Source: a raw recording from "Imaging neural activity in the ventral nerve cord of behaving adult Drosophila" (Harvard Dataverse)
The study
The authors open the dorsal thorax of adult flies, removing flight muscle and part of the gut, to image the ventral nerve cord (VNC) by two-photon microscopy while the tethered fly moves its legs on an air-supported ball.

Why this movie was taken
It is one whole trial from a pan-neuronal set recorded to observe the VNC and used for image registration work. Left: horizontal VNC section, all neurons labelled; cyan, GCaMP6 (calcium; files disagree on 6f or 6s); red, tdTomato (activity-independent); white, both. Cyan rising relative to red reports calcium; changes shared by both suggest tissue motion, which is uncorrected. 0.90 µm/px; orientation unrecorded. Right: infrared side view, scale unknown, black where video is missing (covers 0.6-252.0 s); yellow is a computed tint on pixels that moved. One smoothed scan and one snapshot per frame, 0.632 s apart, 400 frames, so steps and walking direction are unresolved. Air puffs at 9.8, 16.3, 19.1, 23.4, 26.1, 29.7, 35.3, 51.6, 54.0, 56.3, 58.6, 66.0, 116.8, 131.5, 141.9, 182.1, 192.0, 193.5, 206.6, 208.8, 219.4, 227.6, 232.5, 234.8 s. No control group.

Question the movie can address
Does calcium signal in the VNC change with the fly's movements or the puffs, where, and how far can it be separated from tissue motion?

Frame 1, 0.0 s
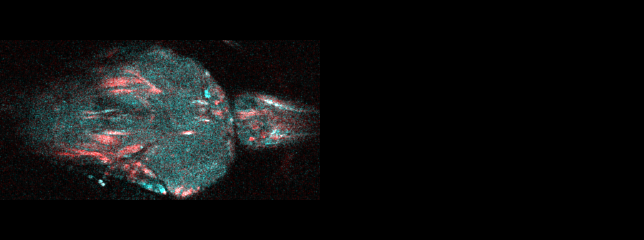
The ventral nerve cord (VNC) is the fly's counterpart of the spinal cord. Its leg neuropils combine descending commands from the brain with sensory input from the limbs, and their motor neurons drive the leg muscles. Somata form a rind around a synaptic core crossed by axon tracts. When neurons fire, calcium enters and GCaMP6 brightens, while tdTomato stays independent of activity and reports where tissue is. Because the label is pan-neuronal, neuropil signal pools sensory, inter- and motor neuron processes. The trial asks whether that signal follows movement or air puffs, which probably excite mechanosensory neurons and provoke movement.

Here the cord appears as a broad neuropil about 135 µm wide and at least 160 µm long, with one flank reaching the edge of the scan. It is joined or closely apposed to a lobe only about 50 µm wide across a dark cleft. GCaMP6 is diffuse and fairly even through the broad core, without an obvious focus. tdTomato dominates elongated bundles, probably tracts, and rounded profiles near the margin that look like somata. A few GCaMP6-rich spots at the margin could be active cells or cells that simply express more sensor. Orientation is unrecorded, so I cannot say which end faces the head.

The first puff is almost ten seconds away and behaviour video has not begun, so this is a pre-stimulus reference, not proof of rest.

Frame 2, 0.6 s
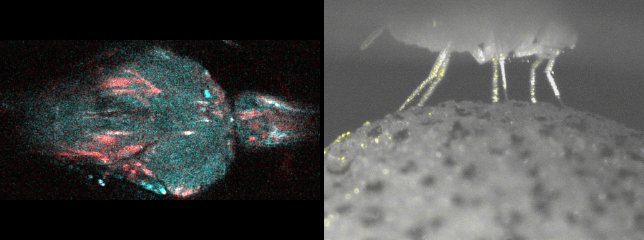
The fly is standing on the ball with its legs extended, and the cord's calcium signal has not clearly changed. Holding this stance needs sustained leg-muscle force. In other work, slow motor neurons, strongly influenced by feedback from leg proprioceptors, control such low-force postural output [PMC7347388], so a pan-neuronal baseline probably includes ongoing postural activity rather than silence.

The motion tint is sparse, lying along bright leg edges and glinting points of the ball. With no earlier video frame I cannot tell a tiny adjustment from flicker of those glints, and nothing here shows a step.

GCaMP6 stays diffuse through the broad core, and the sensor-rich spots at the margin persist without an obvious gain over tdTomato. The tdTomato outlines and bundles sit where they were in the first scan, so the tissue is also still. This makes a stable reference for later movement. No puff has occurred.

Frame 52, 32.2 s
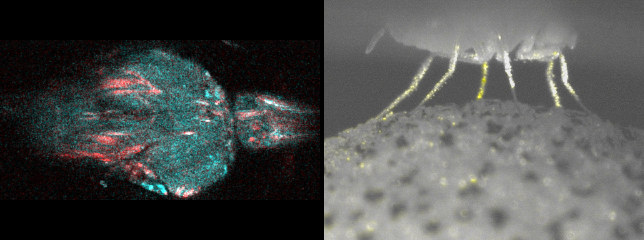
The fly still mostly stands, but each of six puffs jolts its legs and briefly raises calcium through its cord. It holds nearly the same stance at 5.7 s with almost no motion tint. At 10.7 s, after the 9.8 s puff, GCaMP6 is up by about half along the midline of the broad neuropil and by 15-20% in both lateral halves, and most of this is gone by 12.0 s. Similar transients accompany the later puffs, for example at 19.0, 24.0 and 29.7 s, with brief leg and ball motion each time. tdTomato in the same places changes only a few percent, so this is probably real calcium. Puff-driven mechanosensory input and feedback from the jolted legs could both supply it; in other work, some neurons ascending from the VNC respond to puffs [PMC10076225].

A stronger leg movement at 31.0 s, over a second after the last puff, gives a different pattern: one lateral half rises by about three quarters, well ahead of the other half and midline. By 32.2 s the legs have settled in a wider stance and little calcium gain remains. Changes in the cleft and marginal spots accompany small tissue shifts, so they are poor measures of firing.

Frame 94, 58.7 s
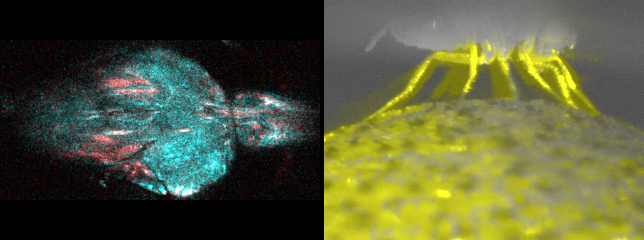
The fly has gone from standing still to vigorous whole-leg bouts, and its cord calcium rises in two patterns. The 35.3 s puff brings only small leg and ball motion, yet by 35.4 s GCaMP6 is up by about a third along the midline and in one lateral half, and by a fifth in the other; it is near baseline again by 36.6 s. From 41.1 to 49.9 s the legs hold one stance and calcium stays low. The 51.6 s puff gives a similar spread-out rise by 52.5 s.

Around the next puff, at 53.7 s, most legs and the ball are moving and the other half takes over, rising by about three quarters. Calcium falls back as the fly pauses near 55.6 s, climbs with a second bout after the 56.3 s puff and is high again at 58.7 s. The tdTomato tracts show no matching gain, so tissue motion alone is a poor explanation.

Brief puff-linked input or reflexes thus seem to reach much of the neuropil, while whole-leg bouts add strong activity in one half. That asymmetry could reflect uneven drive or a tilted plane.

The spots beside the cleft persisted through quiet standing, so they weren't movement signals; their loss by 58.7 s, with altered outlines there, suggests tissue displacement.

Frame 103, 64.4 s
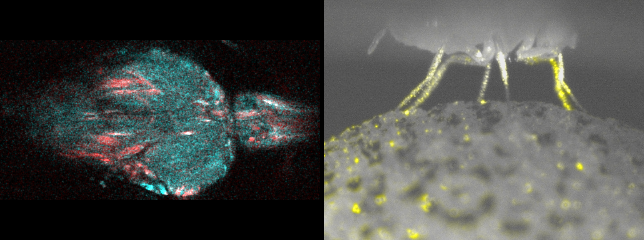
The fly stops walking-like leg movement and its cord calcium falls back with it. The last puff was at 58.6 s, yet the legs and ball keep moving in the samples from 59.4 to 63.2 s, and GCaMP6 stays raised, most strongly in the same lateral half. By 64.4 s the legs are nearly still and the broad neuropil has dimmed and become more even. The tdTomato tracts remain similar in brightness and place, so this is probably a genuine drop in calcium.

Calcium outlasting the puff by more than four seconds while movement continued favours activity tied to movement, from motor circuits, leg feedback or a puff-triggered arousal state, over a brief sensory response alone. Indicator decay may add some lag, and sampling is too coarse to show which changed first.

During movement the neuropil outline distorts, and spots beside the cleft reappear and shift, strengthening the view that they largely reflect tissue displacement.

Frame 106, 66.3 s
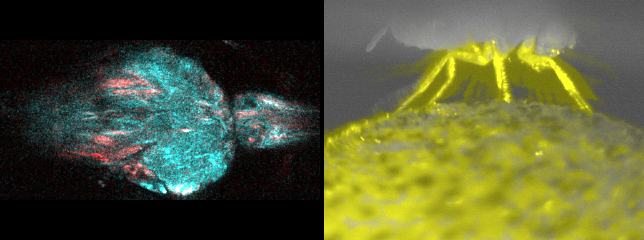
The fly breaks from near-stillness into vigorous movement of several legs, and calcium in its cord surges. At 65.1 s posture and neuropil signal remain quiet. At 65.7 s the legs and ball are already moving and GCaMP6 has begun to rise, by about half, in the lateral half that led earlier; by 66.3 s it is strong in both halves, and the midline has risen too. The sample labelled 65.7 s lasts until 66.3 s and so spans the 66.0 s puff, which means the puff could have triggered the bout. Whether the fly had already begun cannot be resolved.

The early lead of one half followed by a broad rise may combine bout-related drive with the more widespread puff-linked component seen before.

The tdTomato tracts keep nearly the same place and brightness, supporting a real calcium rise. A cluster at the lateral margin, tdTomato-rich before, gains GCaMP6 as well, probably from active cells or processes there. The neighbouring sensor-rich spots do not brighten, so the gain is not uniform. Spots beside the cleft shift and fade again, consistent with displacement. Motor commands and leg feedback remain inseparable.

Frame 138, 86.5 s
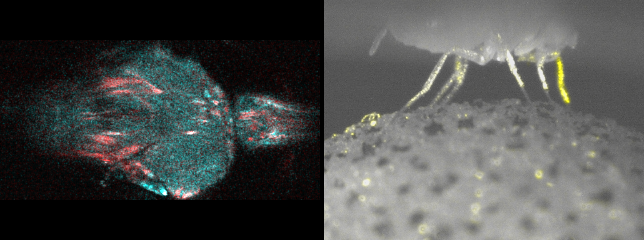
The fly strings vigorous leg bouts together with short pauses before coming to rest, and its cord calcium follows each one. GCaMP6 peaks at 68-69.5 s, at well over twice its standing level in the leading lateral half. It falls at 73.3 s as movement slackens, returns to about twice baseline by 75.2 s with renewed multi-leg movement, dips again in a momentary pause at 76.4 s, and is high from 79.6 to 85.3 s. By 86.5 s the fly stands, with only one leg conspicuously tinted, and the neuropil is dim. Signal therefore seems to scale with how vigorously and how many legs are engaged, although indicator lag and sparse sampling limit that reading.

Bouts continue for about 19 s after the 66.0 s puff, far longer than the puff itself, but the pauses are too short to treat the later ones as fresh, puff-independent starts. Ongoing motor drive and leg feedback, or a puff-triggered aroused state, could sustain them.

The lateral-margin cluster gains GCaMP6 in the bouts and becomes tdTomato-rich again in the pauses, supporting activity there. Its jagged stretching at 79.6 s, however, indicates tissue motion, so its shape and size are unreliable. The tdTomato tracts shift by 1-2 µm without brightening comparably, favouring real calcium change in the broad neuropil.

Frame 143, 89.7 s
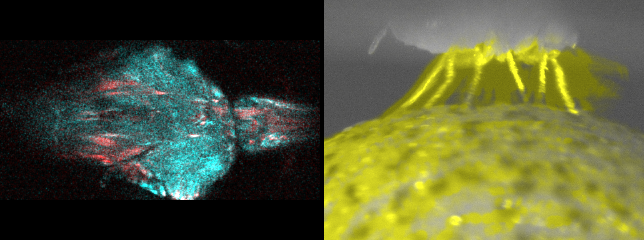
The fly starts a vigorous multi-leg bout, and calcium builds through its cord. It stands almost still at 87.2 s with dim neuropil. By 87.8 s several legs and the ball are moving, and GCaMP6 is already rising in the previously leading lateral half. The other half strengthens by 88.4-89.1 s, while the midline stays dimmer. More than 21 s have passed since the last puff, so the bout was probably self-initiated.

The same half leading again suggests a consistent bias, from uneven drive or a tilted plane sampling different neuropil. The climb over about a second probably combines sustained firing with indicator accumulation and smoothing. Motor commands and leg feedback remain inseparable.

The narrow lobe brightens little, so the rise isn't a uniform gain across the section. The tdTomato tracts hold their place at first, supporting real calcium entry. By 89.7 s they thin and the spots beside the cleft change, so displacement probably contributes to the fine patches and the marginal cluster's white glow.

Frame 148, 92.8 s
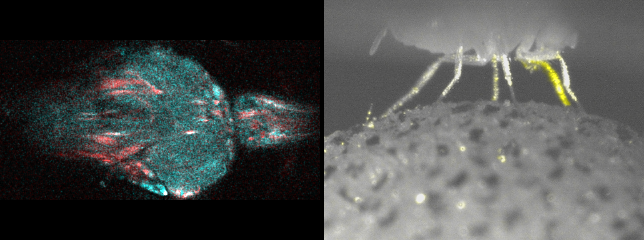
The fly ends its bout and settles into a stance, and cord calcium falls as leg activity winds down. Several legs and the ball move strongly through 90.9 s, with one end leg swung clear of the ball, and GCaMP6 stays high in the leading lateral half. Movement wanes at 91.6 s while that half is still bright. The neuropil has dimmed by 92.2 s, and by 92.8 s it is nearly even, with just one leg still clearly tinted.

This decline probably reflects less motor drive and limb feedback, followed by calcium clearance and sensor decay. Its slight lag behind slowing fits those kinetics, but sampling can't measure it.

The order helps separate signal from motion: the neuropil keeps its angular, distorted outline at 92.2 s, when the leading half has already dimmed, and rounds up only by 92.8 s. Displacement therefore can't easily explain the whole drop. The marginal cluster's white glow also fades, though its contours shift too. No puff occurred, so offset, like onset, was probably self-generated.

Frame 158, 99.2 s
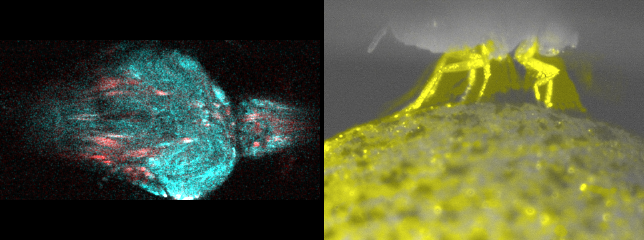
The fly stands still, then launches another whole-leg bout, and its cord calcium builds over the first seconds of movement. At 94.1-95.4 s legs and ball are almost motionless and the neuropil is dim. Movement and calcium first appear together in the 96.0 s sample, when GCaMP6 has risen by only about a third in the usual leading half and hardly at all in the other. By 96.6-97.3 s that half is nearly doubled and the other is up by almost half. The build-up fits calcium accumulating during sustained firing plus sensor kinetics; which began first, movement or firing, is not resolved. The last puff was 30 s earlier and the fly had stood still, so the bout was probably self-initiated.

At 97.3 s the main tdTomato tracts lie within about a micrometre of the quiet state and have not brightened, supporting real calcium entry. The gain includes a brighter patch toward the cleft-facing edge, perhaps a more strongly recruited leg-circuit region.

By 99.2 s, with some legs sharply bent, the cord has shifted by 2-3 µm, tracts thin and the patch gives way to curved streaks. Activity stays high, but tissue displacement now probably shapes that fine pattern.

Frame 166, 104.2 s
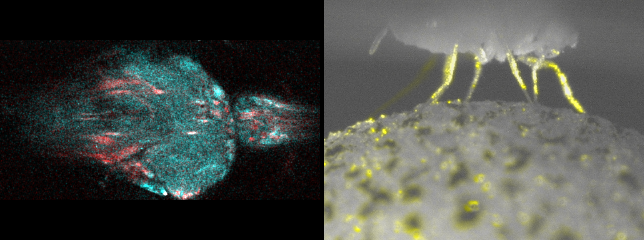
The fly keeps moving for about four more seconds, then stops abruptly, and its cord calcium falls with the bout. All visible legs and the ball are in motion in the samples through 103.6 s, but less so around 100.4 s, and the leading lateral half dips there before strengthening again to about twice baseline by 102.3 s. Calcium therefore seems to follow the vigour of movement within a bout as well as its start and end. The other half varies more irregularly. By 104.2 s the legs and ball are nearly still and the neuropil is dim and almost even. No puff has come for 38 s, so both maintenance and stopping were probably self-generated.

Signal at 103.6 s, the last moving sample, is still within the range seen during the bout, so the neuropil gives no clear warning of the stop at this sampling. Most of the drop then occurs within one sample, probably as motor drive and limb feedback end together.

The curved streaks vanish by 99.8 s in mid-bout, supporting displacement as their source. At the stop, the tdTomato tracts become clearer as GCaMP6 dims, so a shared brightness loss can't explain the drop, although some plane shift remains possible.

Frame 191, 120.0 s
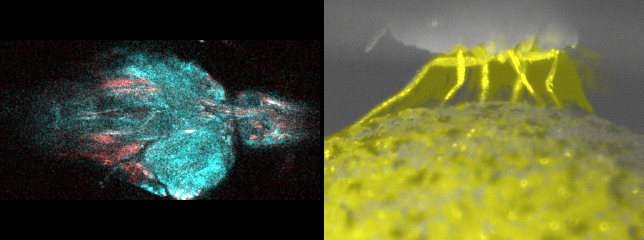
The fly stands almost still for over ten seconds, then breaks into whole-leg movement at the 116.8 s puff, and cord calcium follows in two steps. The faint GCaMP6 gain remaining at 104.2 s is gone by 106.7 s, probably as residual calcium clears and the sensor decays. A leg shifts position between 106.7 and 109.3 s without a visible rise, so small adjustments seem to recruit too little activity to show here.

The fly is still quiet at 116.2 s. At 116.8 s, as the legs are jolted, GCaMP6 rises by a similar fifth or less in both halves and the midline. By 117.5 s a bout is under way and the usual half pulls ahead, reaching about 1.9 times baseline by 118.7 s. tdTomato in that half changes little, strong evidence for real calcium. The even first step resembles earlier responses to puffs without long bouts, and the asymmetric second step resembles self-initiated bouts. The puff probably drives a brief widespread response and also triggers the bout.

By 120.0 s both halves are bright, with the cleft-facing patch strongest again. Tracts now appear to cross toward the narrow lobe and nearby spots change, so displacement or plane shift contributes at that edge.

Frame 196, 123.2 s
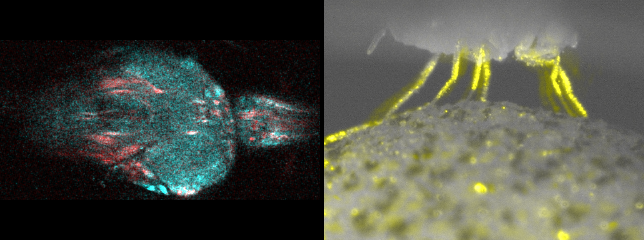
The fly's puff-associated bout slackens in steps, and its cord calcium eases in the same steps. Leg and ball motion decline from 120.6 s, pick up at 122.5 s and drop sharply by 123.2 s. GCaMP6 in the leading half is about twice baseline through 121.3 s, dips at 121.9 s, recovers a little with the pickup at 122.5 s, and is clearly dimmer and more even at 123.2 s, when legs still show motion but the ball moves much less. Calcium following even a one-sample pickup suggests that motor drive and limb feedback are tracked on a scale of about a second, despite clearance and sensor decay. Movement has not wholly stopped, so this may be a lull rather than the end of the bout.

The apparent tract crossing toward the narrow lobe is gone by 120.6 s and the spots beside the cleft return, while the leading half stays bright. That early change therefore reflects displacement rather than the calcium decline. From then on the tdTomato tracts stay nearly in place, supporting real dimming. A few GCaMP6-rich profiles at the margins stand out at 123.2 s as neuropil fades, perhaps because those cells have returned to the plane rather than become active.

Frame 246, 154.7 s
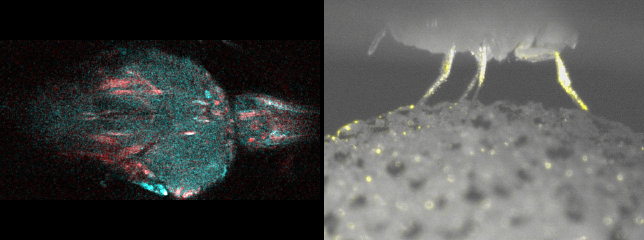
The fly alternates between standing and whole-leg movement, and its cord calcium keeps tracking that behavioural state. The bout that slackened at 123.2 s resumes at 123.8 s, with GCaMP6 back to about twice baseline, and ends by 126.9 s. Puffs at 131.5 and 141.9 s then each start a bout within about a second. In the 131.4 s sample the midline rises most, by about a third; the usual half takes the lead only as the bout develops at 132.0-132.6 s. So a brief puff-linked response again seems to precede bout activity.

The second bout pauses at 144.6-145.3 s with calcium nearly down, and restarts at 145.9 s, four seconds after the puff. There the usual half rises first, with little gain elsewhere, as in bouts without a recent puff. It stays about doubled through 150.3 s, which favours motor drive and leg feedback over a brief sensory response.

The stances at 128.2, 138.9 and 154.7 s differ in leg placement but share a low, fairly even signal, so a particular posture recruits too few neurons to show in this pooled label. tdTomato shows no gain matching the bouts, supporting real calcium change. One bundle near the sensor-rich margin is slowly fading, however, which suggests gradual drift of the imaged tissue. The GCaMP6-rich marginal profiles persist during standing, so they probably reflect high sensor expression or steady activity.

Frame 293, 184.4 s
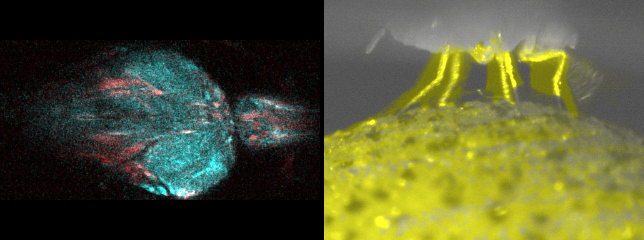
The fly mostly stands, then shifts to whole-leg movement after the 182.1 s puff, and its cord calcium rises with that shift. At 159.8 s legs at one end of the body swing above a nearly still ball, perhaps grooming or searching. GCaMP6 rises by about a tenth in the usual half for that one sample, with no clear change in the other half. tdTomato there rises about half as much, so tissue motion may contribute, but a small local recruitment of leg circuits is likely. In other work, brain-wide calcium rose when flies walked but not when they groomed [PMC6395010]. Small ball motion at 169.3 s brings no clear rise, and the signal stays low through 181.3 s.

Around the puff, at 181.9 s, the legs are jolted and the midline rises by about a quarter, with less in the usual half; calcium is almost back by 182.5 s. The whole-leg bout develops only at 183.8 s, and the usual half then climbs to about 1.75 times baseline by 184.4 s. The puff probably triggered this bout after a delay of more than a second, with a separable early response.

The tdTomato tracts show no matching gain, supporting real calcium entry. GCaMP6-rich profiles near the cleft and lateral margin fade as neuropil brightens, so displacement probably changes those edges.

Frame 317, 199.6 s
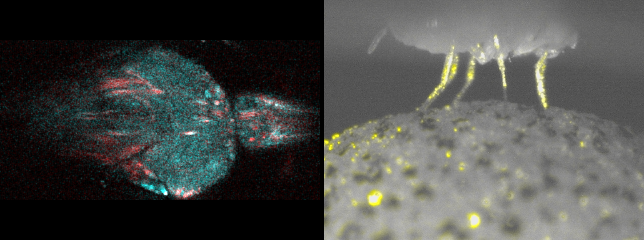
The fly stops after its first puff-associated bout, then makes a second bout and stops again, with cord calcium following each change. By 186.9 s the legs and ball are nearly still and the broad neuropil has dimmed. A brief leg movement at 187.6 s, five seconds after any puff, lifts both halves and the midline by a further 10-20% for about one sample, so a small, even rise can occur without a puff. Calcium is low again in a different stance by 189.5 s.

At 192.0 s, with the next puff, legs and ball are displaced slightly and GCaMP6 rises by about a fifth to a third in the midline and the less active half, but only modestly in the usual half. It is back to baseline by 192.6 s. This brief response could combine puff-driven sensory input, reflex activity and limb deflection. Around the second puff, at 193.3 s, movement builds and the usual half rises; by 194.5 s whole-leg movement is vigorous and that half is bright, staying so at 197.1 s. The puffs probably triggered or reinforced this bout.

By 199.6 s the fly stands and the signal is low and nearly even. tdTomato shows no rise and fall to match, supporting real calcium change, although the bundle on the sensor-rich side keeps fading slowly. Sensor-rich profiles beside the cleft look altered during movement and clear again at rest, consistent with reversible displacement there.

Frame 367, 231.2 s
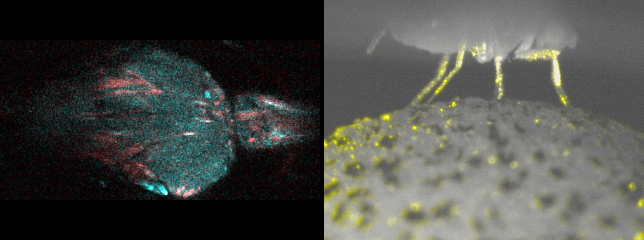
The fly makes two more whole-leg bouts, and responds to other puffs with only a brief calcium rise. After the 206.6 s puff its legs move slightly, and by 207.3 s GCaMP6 is up by about 40% in the midline, 30% in the less active half and less than 20% in the usual half; it then falls without a long bout. After the 208.8 s puff the legs and ball move vigorously, and at 210.3 s the usual half is strongest, at about twice baseline. The fly stands again at 215.4 s with dim neuropil. The 219.4 s puff first raises the midline most, and by 220.4 s a bout is under way with both halves bright and the usual half leading.

The 227.6 s puff is more telling. Legs and ball jolt, and the midline rises by about a third with a smaller gain in the usual half, but no sustained whole-leg bout follows. A second, weaker rise accompanies settling movements at 228.8 s. By 231.2 s the legs are rearranged, the ball barely moves and calcium is low, so the response was real but short.

tdTomato changes only a few percent in those regions after the 206.6 and 227.6 s puffs, supporting real calcium change, while altered profiles beside the cleft during bouts again suggest local displacement.

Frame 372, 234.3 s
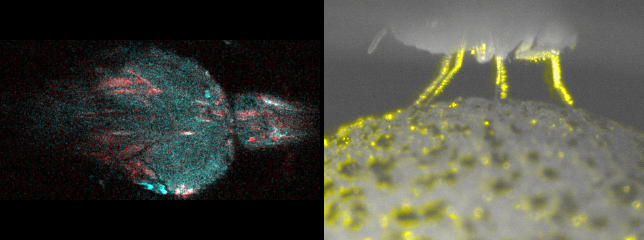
The fly keeps its footing through the 232.5 s puff, but calcium rises briefly in its cord. At 232.4 s, in the sample that contains the puff, all visible legs and the ball are strongly tinted, yet the feet hold their places and the ball ends up only slightly displaced. Air probably nudged the fly or ball, perhaps with a brief bracing adjustment rather than stepping.

In that same sample GCaMP6 is up by about a fifth along the midline and somewhat less in the less active half, and least in the usual half, where bouts are strongest. Most of this is gone by 233.1 s. tdTomato there changes by no more than about 3%, so firing is a better explanation than displacement. Puff-driven sensory input, a bracing reflex and feedback from deflected limbs could each supply it. The signal is small and needs comparison with the preceding scans to see, but its spread differs from that of whole-leg bouts.

At 234.3 s leg and ball tint strengthens around the next puff, again with little change in stance, and calcium has not yet risen; that puff comes late in the sample. The sensor-rich profiles at the cleft and lateral margin alter, consistent with a slight tissue shift.

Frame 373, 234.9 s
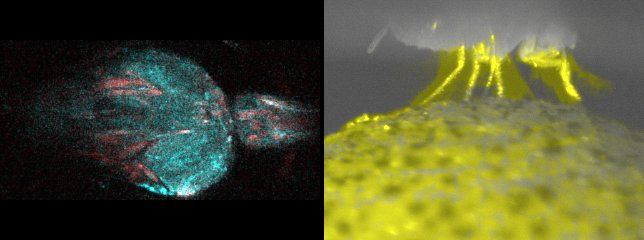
The fly turns bracing into a whole-leg bout, and calcium surges through its cord within one sample. At 234.3 s the feet still held their footing; by 234.9 s all visible legs have changed position, the middle legs have separated and the ball is turning fast. GCaMP6 is up by about half in the usual half and by about a third in the other half and midline, which remains dimmer in absolute terms.

This makes a useful pair with the 232.5 s puff, which brought no bout and only a weak, brief rise favouring the midline. The same kind of stimulus seems to engage the usual half strongly only when leg circuits start a bout, though the first puff could have primed the second response. The 234.8 s puff falls at the end of the preceding, still quiet sample, so this surge probably develops within about 0.8 s of it. That is quick but plausible for GCaMP6, and the order of puff, movement and calcium inside that interval is unresolved.

The tdTomato signal in the neuropil changes far less than GCaMP6, supporting real calcium entry. The sensor-rich spots beside the cleft vanish and the lateral-margin profile thins, consistent with local displacement.

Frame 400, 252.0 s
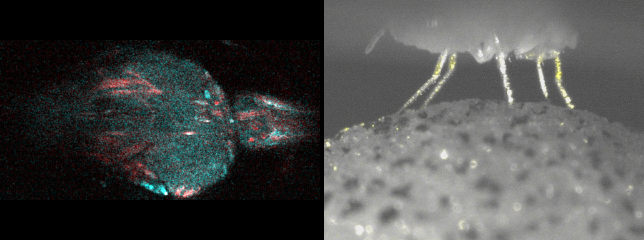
The fly ends its last sampled bout and returns to standing, and its cord calcium drains away. At 237.5 s its legs still move and the ball turns less, while GCaMP6 has already eased but stays strongest in the usual half. By 240.6 s the fly holds a stance that it keeps through 252.0 s, with only faint leg tint. The neuropil is much dimmer by then, with a slight, nearly even residue across both halves and the midline that fades over the following seconds. Most of the drop therefore accompanies the loss of motor drive and leg feedback; the faint tail is probably calcium clearance and sensor decay, perhaps with some lingering circuit activity and slow fading of the tissue signal.

The main tdTomato tracts stay in place, and tdTomato shows no drop comparable to GCaMP6 as movement stops, supporting real dimming. The sensor-rich spots beside the cleft return and stay through the quiet stance, and the lateral-margin cluster becomes tdTomato-rich again, so displacement at these edges is reversible. With no puffs after 234.8 s, low calcium again accompanies standing, though this association cannot separate motor commands from feedback.

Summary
The VNC turns descending commands and limb feedback into motor output, and firing neurons admit calcium, brightening GCaMP6. Over 252 s this fly switched between standing and whole-leg bouts, and calcium in its broad neuropil followed. The signal was low and even during standing (49.9, 106.7, 154.7, 252.0 s). During sustained bouts it roughly doubled in one lateral half, with gains of about 45% in the other half, a third along the midline and under a fifth in the narrow lobe. Several bouts began at puffs (53.7, 116.8, 193.3, 219.4 s); those at 87.8 and 96.0 s began from standing 20-30 s after the last puff and were probably self-initiated. Puffs without a long bout also raised calcium, but briefly, for about a second, and over a wider area (10.7, 19.0, 35.4, 207.3, 227.6, 232.4 s). tdTomato changed only a few percent in these regions during movement, while profiles beside the cleft came and went with displacement of 1-3 µm. Slow drift was also present: a tdTomato bundle on the sensor-rich side lost about three quarters of its brightness, and its GCaMP6 fell too, while the marginal cluster lost only about a tenth.

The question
Yes for movement, and partly for puffs. Calcium clearly rises with whole-leg movement, with or without a recent puff (87.8, 96.0, 117.5 s). Puffs add a short rise across both halves and often strongest along the midline, unlike the one-sided start of self-initiated bouts. At 232.4 s it appeared, about a fifth at the midline, while the feet held their footing. Every such puff also jolted legs or ball, and a brief leg movement without a puff at 187.6 s gave a similar even rise. Sensory input, reflexes and limb feedback therefore cannot be separated. Tissue motion can't explain the broad changes, which tdTomato doesn't share, but it makes cleft and margin profiles and fine patches unreliable, and slow drift makes distant times hard to compare. Which of movement and calcium came first remains unresolved.

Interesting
1. The same lateral half responds most in every sustained bout, and the corresponding side of the image also responds most in two other flies of this set. A cause shared by the preparations, such as a tilted plane or the side of dissection, therefore seems likelier than this fly's own bias. I am confident of the pattern, not the cause. Volumetric, registered GCaMP6/tdTomato ratios with both sides' legs tracked, and the preparation mirrored, would test it.

2. Puffs and bouts recruit different patterns: widespread and brief, versus one-sided and sustained. Legs swinging over a nearly still ball at 159.8 s gave only about a tenth, in the usual half, some of it perhaps motion. In other work the brain brightened with walking but not grooming [PMC6395010], and some neurons ascending from the VNC respond to puffs [PMC10076225]. Confidence is moderate for the puff pattern, low for the single leg swing. Puffs with legs immobilised or off the ball, and with leg proprioceptors silenced, would separate sensory drive from feedback.

3. Puffs up to 35.3 s brought mostly brief jolts, whereas many from 51.6 s on were followed by bouts of seconds, and the self-initiated bouts at 87.8 and 96.0 s came soon after the dense puffs. Sensitisation or lingering arousal could explain this, though chance is plausible; confidence is low. Randomised puff trains and no-puff trials, with bouts scored from full-rate video, would test it.

